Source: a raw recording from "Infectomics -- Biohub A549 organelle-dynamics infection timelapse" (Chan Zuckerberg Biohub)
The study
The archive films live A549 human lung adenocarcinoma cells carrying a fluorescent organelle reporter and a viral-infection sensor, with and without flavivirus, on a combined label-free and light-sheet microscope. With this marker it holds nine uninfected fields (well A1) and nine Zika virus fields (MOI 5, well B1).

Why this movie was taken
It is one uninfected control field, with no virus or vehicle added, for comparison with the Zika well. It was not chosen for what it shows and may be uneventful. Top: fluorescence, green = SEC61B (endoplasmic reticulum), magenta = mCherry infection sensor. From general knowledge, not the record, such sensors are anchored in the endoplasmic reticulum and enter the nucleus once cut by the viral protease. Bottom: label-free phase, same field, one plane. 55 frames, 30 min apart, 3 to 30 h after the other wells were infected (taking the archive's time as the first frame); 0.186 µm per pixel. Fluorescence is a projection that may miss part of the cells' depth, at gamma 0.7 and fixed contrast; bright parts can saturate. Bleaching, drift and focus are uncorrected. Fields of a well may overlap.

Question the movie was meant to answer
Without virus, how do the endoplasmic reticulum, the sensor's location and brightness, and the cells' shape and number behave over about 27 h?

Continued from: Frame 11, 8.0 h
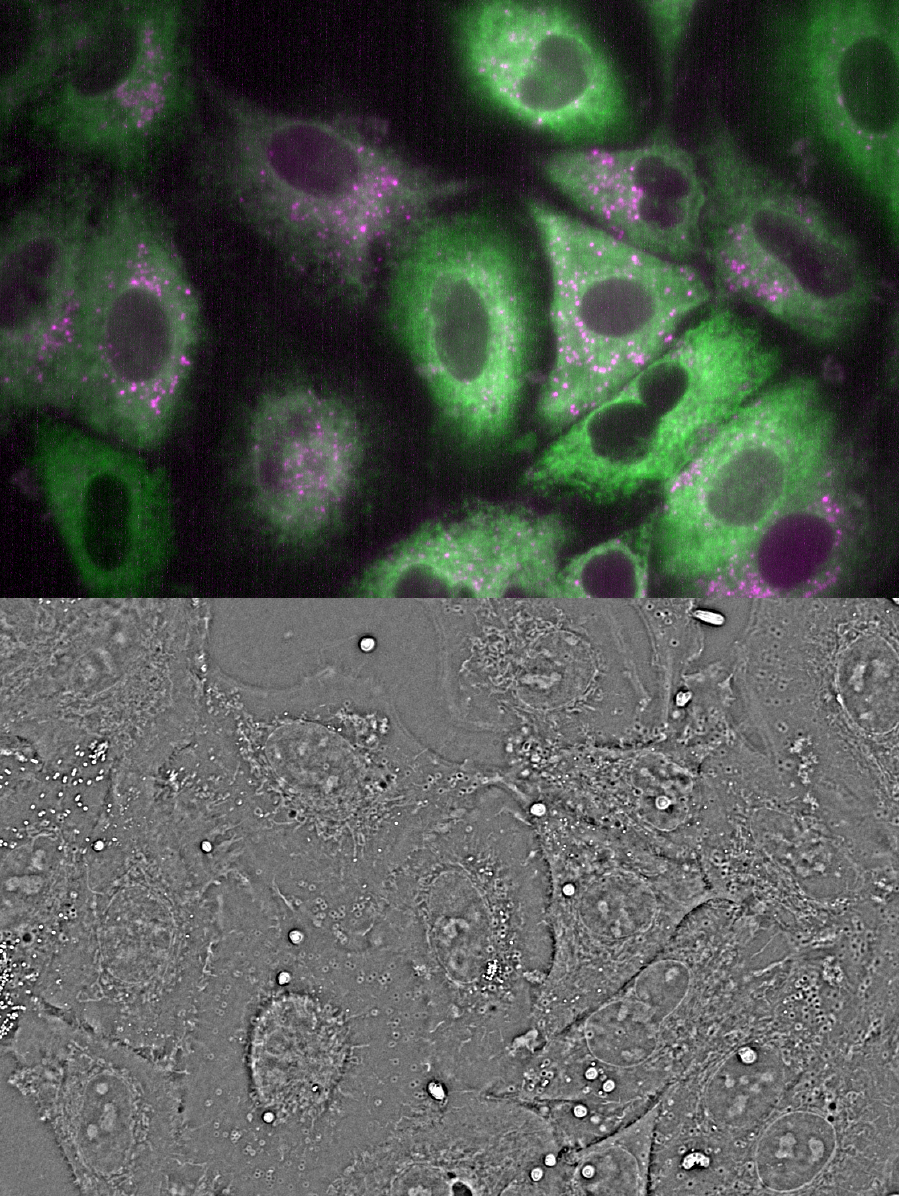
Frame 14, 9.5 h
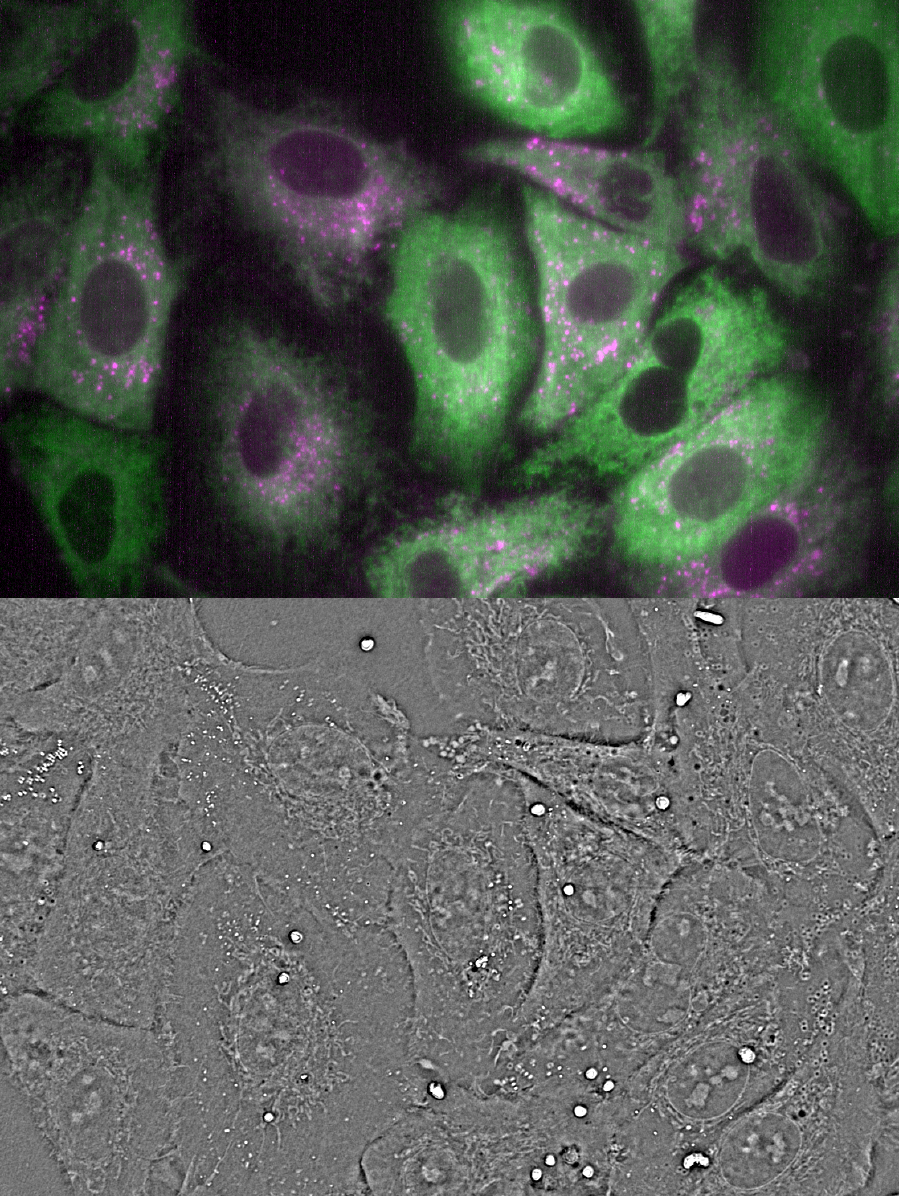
The upper daughter changes from compact to a tapered wedge, extending toward the gap as the low-SEC61B cell withdraws its process from that side. mCherry puncta line up along the extension, probably lysosomes riding microtubules. ER strands now cross its nucleus, suggesting deep folds that have persisted more than four hours after mitosis. The lower daughter's nucleus has broadened into a smooth oval, as expected in G1.

The cell with the constricted nucleus bulges into its triangular neighbour, whose pointed corner retracts. Its two lobes again nearly separate, so binucleation remains possible.

The isolated cell's ER looks broad again from 8.5 h, and a clear nucleus reappears with puncta on one side. Thin ER returns in most cells together and the phase margin never narrowed, so this is mostly focus recovering rather than respreading. Its nucleus, with nucleoli, was not lost, so it was not in mitosis. The faint mCherry in that nucleus matches the virus-free baseline and is probably uncovered rather than gained.

Most cells again share a displacement, which is stage drift; only movement relative to neighbours, such as the upper daughter's extension, counts as migration.

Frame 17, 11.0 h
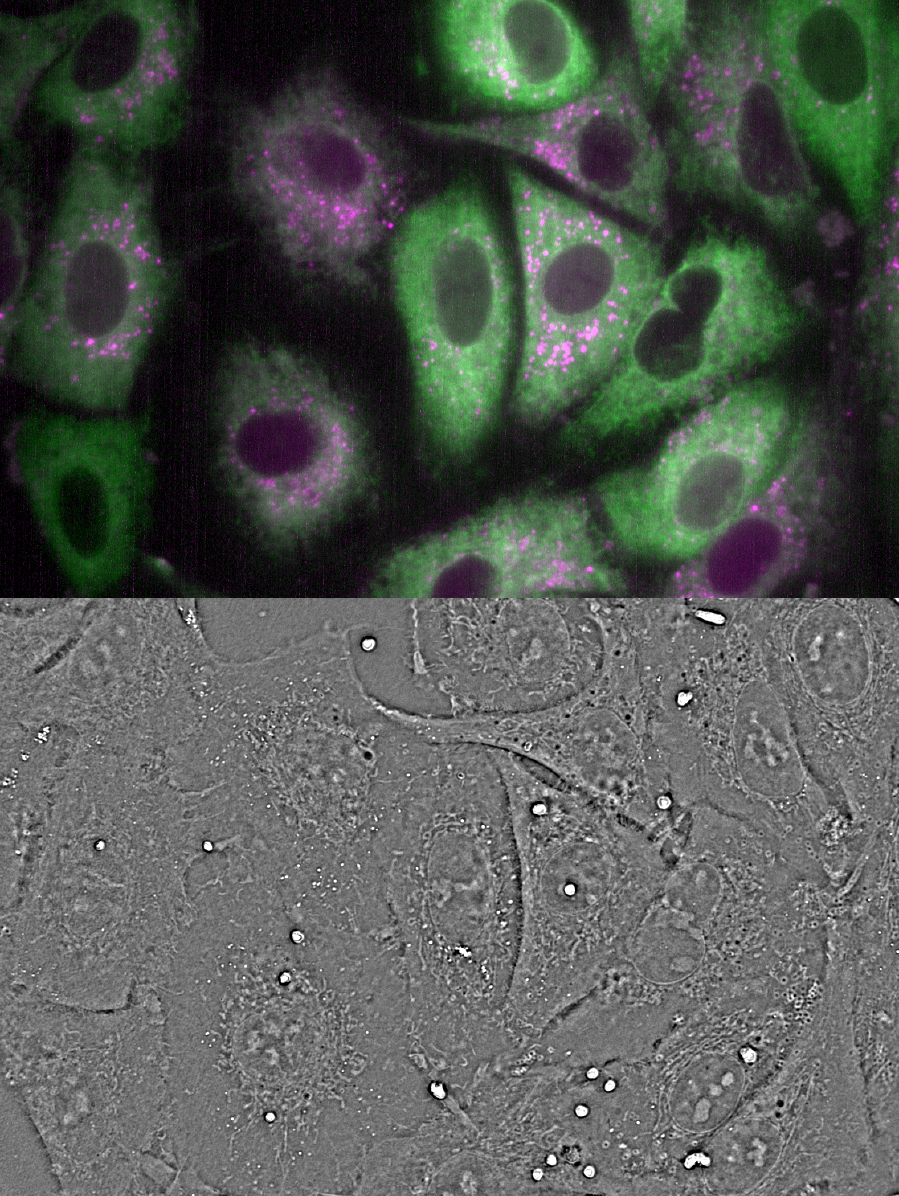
The upper daughter is polarising into a migrating cell. Its process lengthens steadily past the oval cell to the gap, where phase shows a smooth concave rim, probably a margin under tension between adhesions. mCherry puncta regroup beside the nucleus on that side, perhaps lysosomes gathered near the centrosome. The ER strands across its nucleus are gone by 10.5 h, leaving a shallow notch, so those folds were probably temporary, further weakening the missegregation reading.

The constricted nucleus keeps its ER indentation, but by 11.0 h the neck is open again, favouring one nucleus.

In the triangular cell, mCherry puncta look brighter and larger, clustering below the nucleus. Lysosomal accumulation or fusion would fit, though sharper focus may contribute.

The isolated cell's nucleus turns from upright to crosswise. Its ER looks more compact by 11.0 h, but thin ER fades in most cells together and its broad phase margin persists, so this is mostly focus. Diffuse nuclear mCherry looks clearer in this and other dim cells. In the isolated cell it has not risen: the SEC61B signal over the nucleus falls about threefold between 10.0 and 11.0 h, so a steady baseline is unveiled rather than added to by cleavage.

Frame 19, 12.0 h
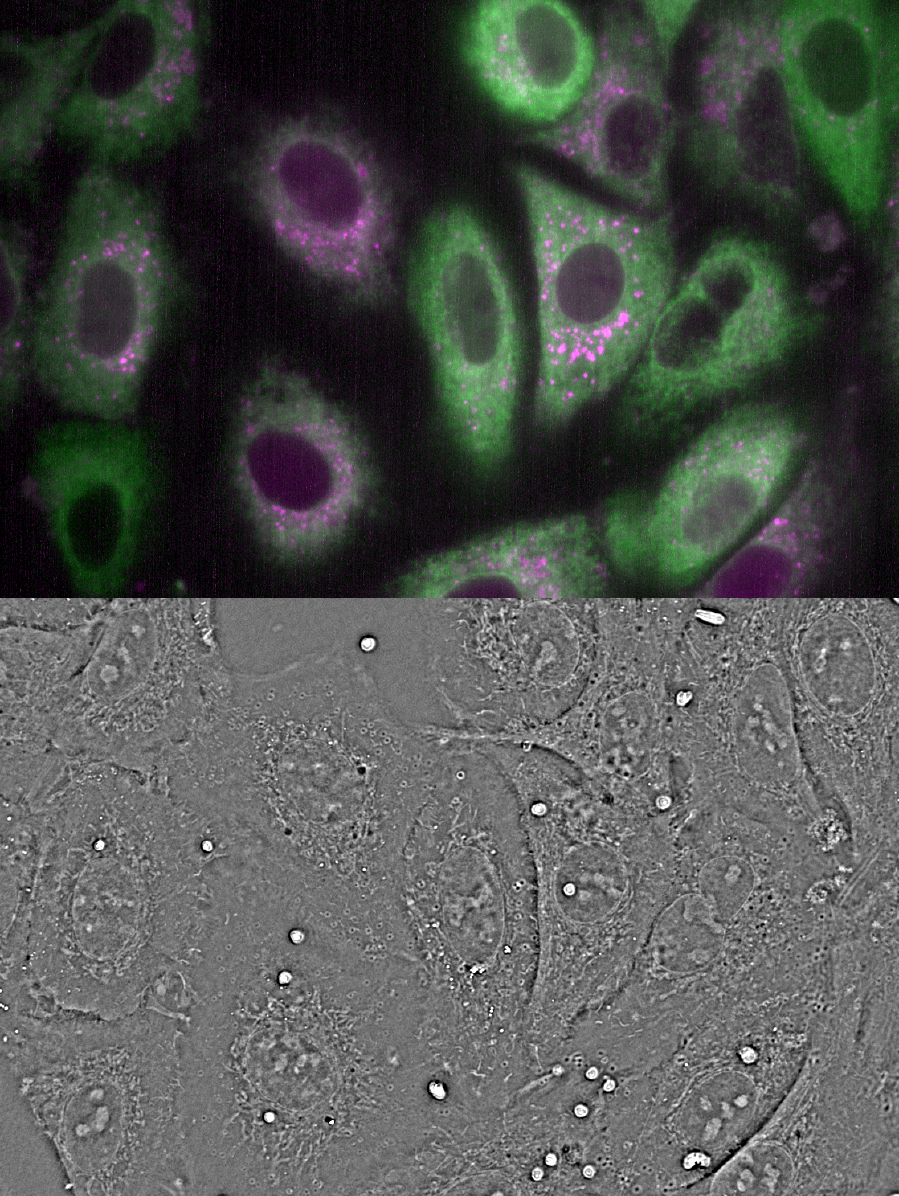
The upper daughter reverses its migration attempt. Its process loses ER progressively until only a short wedge remains, while phase still shows a thin strand toward the gap and the concave rim is lost. It probably failed to anchor firmly enough to pull the cell body forward, though thin ER also fades across the field as focus shifts.

In the triangular cell, scattered mCherry puncta gather into a dense band below the nucleus over successive frames. Inward lysosome transport would fit, as this cell keeps its outline. In the low-SEC61B cell at the gap, puncta also appear drawn in below the nucleus as its ER looks more compact, which may be mostly focal. Its nucleus is less veiled, so its clearer mCherry is probably uncovered baseline.

ER strands cover the lower lobe of the constricted nucleus, and phase shows two adjoining outlines, reopening binucleation. The oval cell and its nucleus narrow together, consistent with elongation. The isolated cell's nucleus turns obliquely again.

Most cells share a displacement, which is stage drift, so only changes of shape and of position relative to neighbours are read as cell behaviour.

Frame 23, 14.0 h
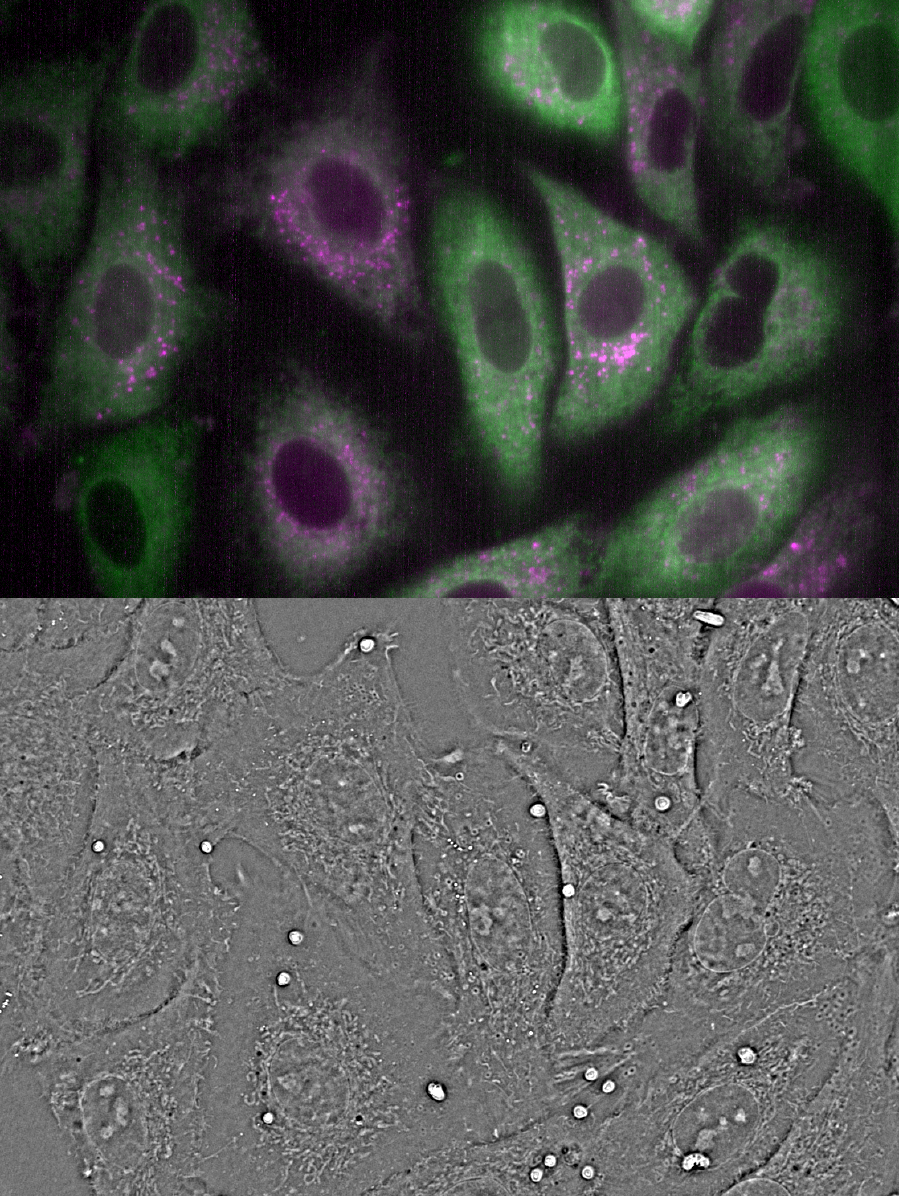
The low-SEC61B cell at the gap is making its most sustained protrusion so far. From 12.5 h its ER draws into a point ahead of the nucleus, and by 14.0 h phase shows the margin reaching across the bare substrate with a fibrous tip, flanked by concave edges. That suggests a front under tension from a new adhesion. Its mCherry puncta stay in a crescent behind the nucleus, so lysosomes need not lead its turns.

The upper daughter abandons its sideways process by 12.5 h and elongates at right angles, with a narrowed nucleus and an ER-bearing tail between neighbours. Crowding probably helps align it.

In the triangular cell, puncta fuse or pack into a tighter patch below the nucleus. ER clears from the lower lobe of the constricted nucleus, leaving a one-sided wedge and open neck, yet phase still outlines two rounded bodies, so binucleation stays unresolved.

No nucleus gains mCherry.

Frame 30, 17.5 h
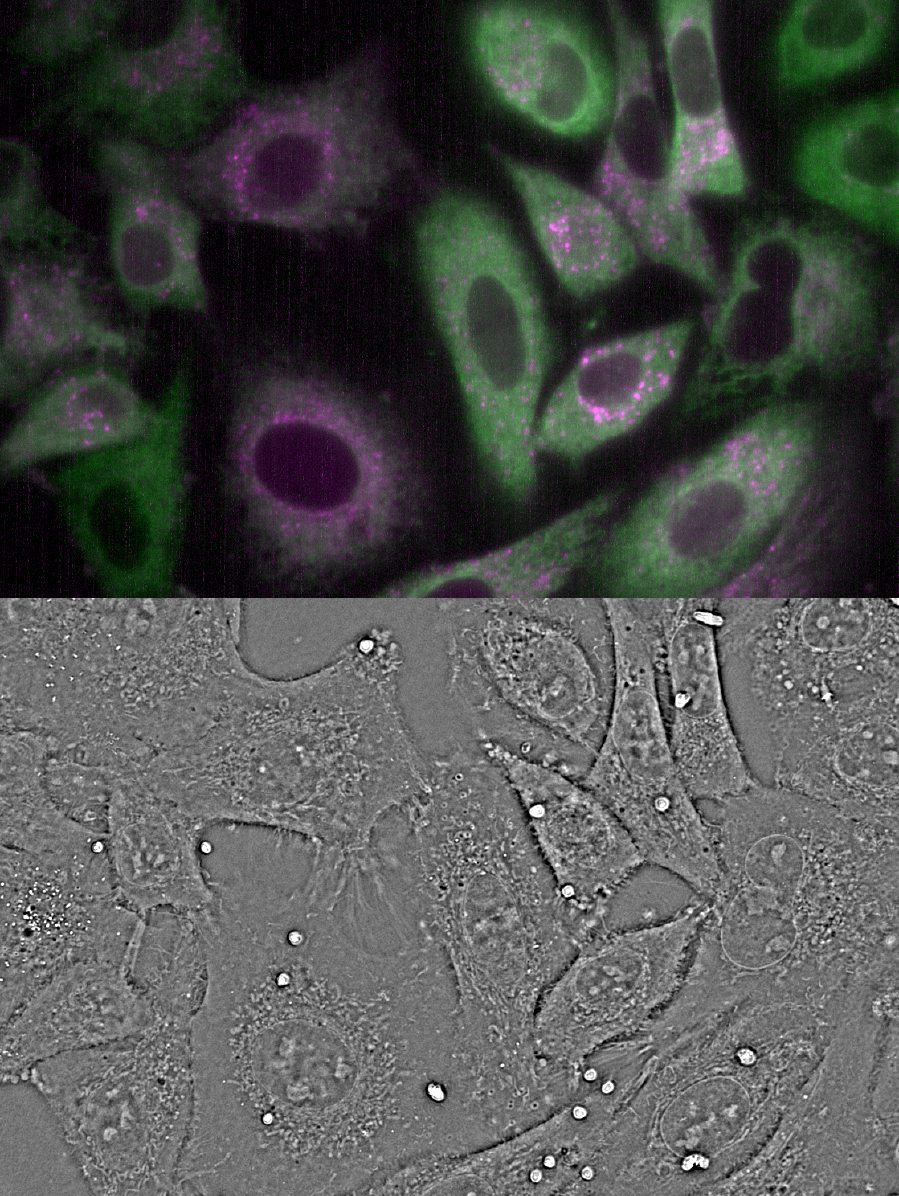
Several cells divide in this interval, so the culture is cycling normally without virus. In the triangular cell, the packed puncta now look like a prelude to mitosis. At 14.5 h its nuclear mCherry falls by about 60% while the SEC61B signal there rises only slightly and the nucleus keeps a sharp outline. A soluble mCherry pool has probably leaked out before ER membrane could enter; in other vertebrate cells nuclear proteins escape in prophase, before the lamina breaks down (PMC8823707). The baseline nuclear mCherry may therefore be largely soluble. The cell rounds up by 15.0 h and is two daughters by 15.5 h. By 17.5 h the lower daughter has a clear nucleus ringed by puncta, while ER and puncta cover the upper one's.

The bright cell at the right edge is also two by 15.5 h, and a left-edge cell rounds at 14.5 to 15.0 h and respreads, probably another division. The SEC61B-moderate cell on the left contracts at 16.0 h around a dark, ER-free band, probably a metaphase plate, then splits by 16.5 h and respreads.

The low-SEC61B cell keeps its anchored tip at the gap but turns its nucleus crosswise and retracts the opposite margin, leaving fibres. The constricted nucleus holds its one-sided ER wedge and open neck, favouring one nucleus. Even after these divisions, mCherry stays mainly punctate, with no nuclear accumulation.

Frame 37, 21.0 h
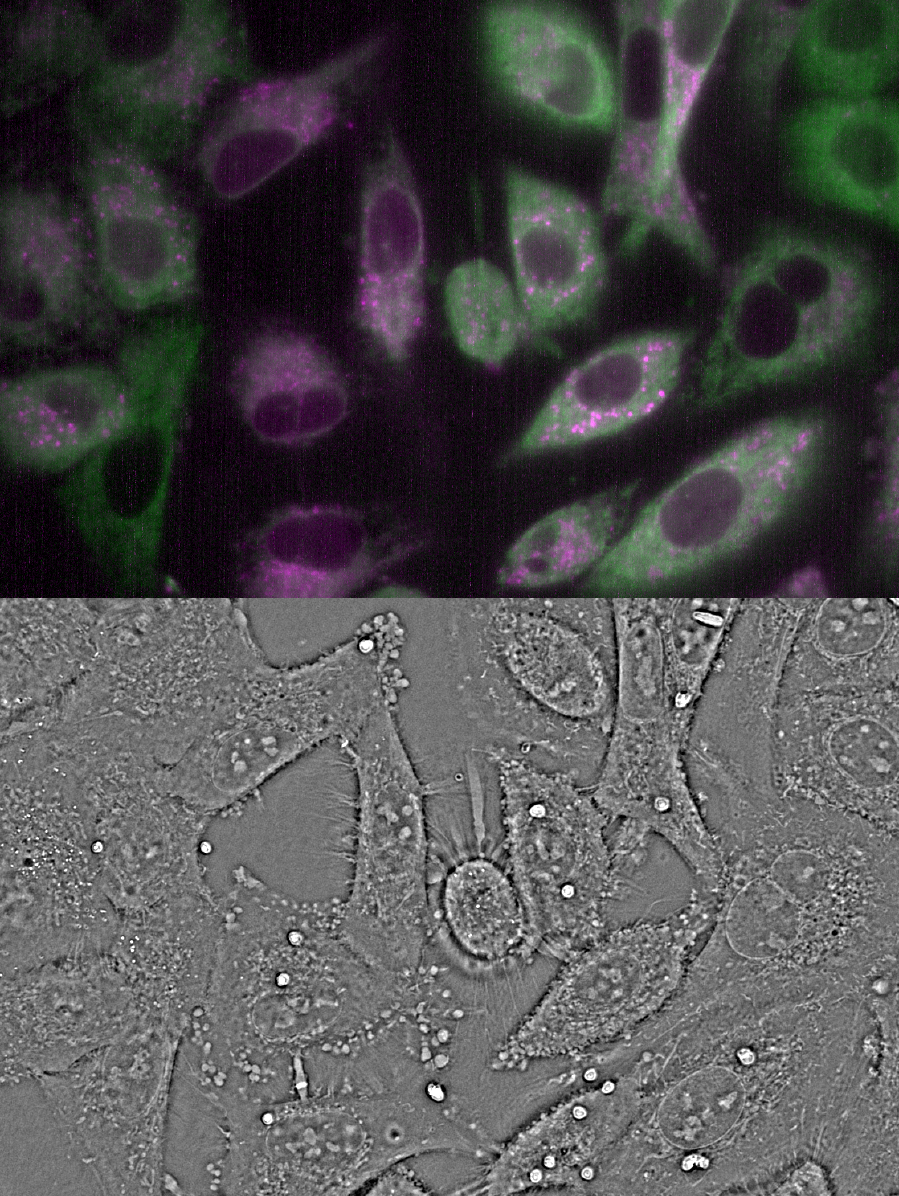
A burst of mitoses runs through this virus-free field. The low-SEC61B cell at the gap rounds by 18.5 h, its mCherry puncta around a dark, ER-poor centre, probably chromosomes, and is two blebbing daughters by 19.0 h. The isolated cell still has an intact nucleus at 19.0 h, is rounded around an ER-free centre at 19.5 h and is two daughters by 20.0 h. Both pairs respread quickly as ER-rimmed nuclei re-form. The isolated cell's upper daughter has an ER septum across its nucleus, perhaps temporary early-G1 lobing. A cell at the field's lower edge also rounds by 19.5 h, and by 21.0 h a small spreading cell lies there beside the large-nucleus cell, so it probably divided too. The oval cell loses its smooth nucleus between 20.0 and 20.5 h, then rounds further on retraction fibres, probably in mitosis and not yet divided.

In both new pairs, nuclei again carry faint diffuse mCherry, roughly as their mothers did. A small soluble pool probably re-enters after envelope reassembly, so faint nuclear signal alone does not indicate infection.

The triangular cell's upper daughter now shows a clear nucleus. In the cell with the constricted nucleus, ER closes the neck from 20.0 h, weakening my preference for one nucleus.

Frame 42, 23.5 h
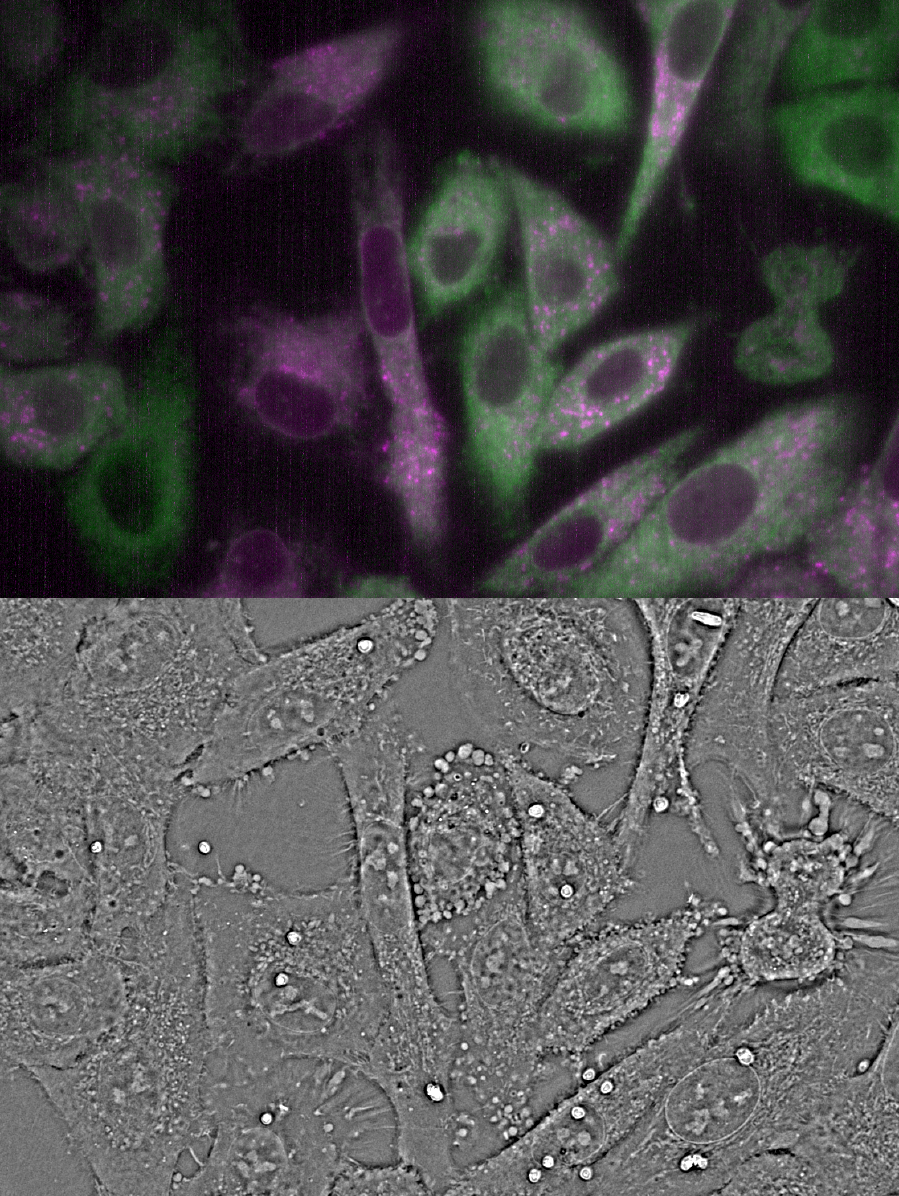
Mitosis keeps sweeping through the virus-free field. The oval cell, rounded at 21.0 h, has two daughters by 21.5 h; by 22.0 h both have clear nuclei with SEC61B-rich ER around them, confirming that its rounding was mitotic. The lower daughter flattens quickly while the upper one is still blebbing at 23.5 h.

The cell with the constricted nucleus enters mitosis abruptly. Both profiles are intact at 22.5 h and gone together at 23.0 h, leaving coarse ER strands around dark patches, probably chromosomes. By 23.5 h two blebbing bodies are joined at a waist, with retraction fibres. Synchronous breakdown fits one lobed nucleus or two nuclei sharing cytoplasm; no third body is evident. A left-edge cell also rounds around an ER-poor centre and splits by 23.5 h.

The isolated cell's upper daughter loses its nuclear septum, supporting temporary early-G1 lobing. The neighbouring low-SEC61B daughter stretches into a spindle, its puncta filling the lengthening process. No nucleus clearly accumulates mCherry, even after these divisions.

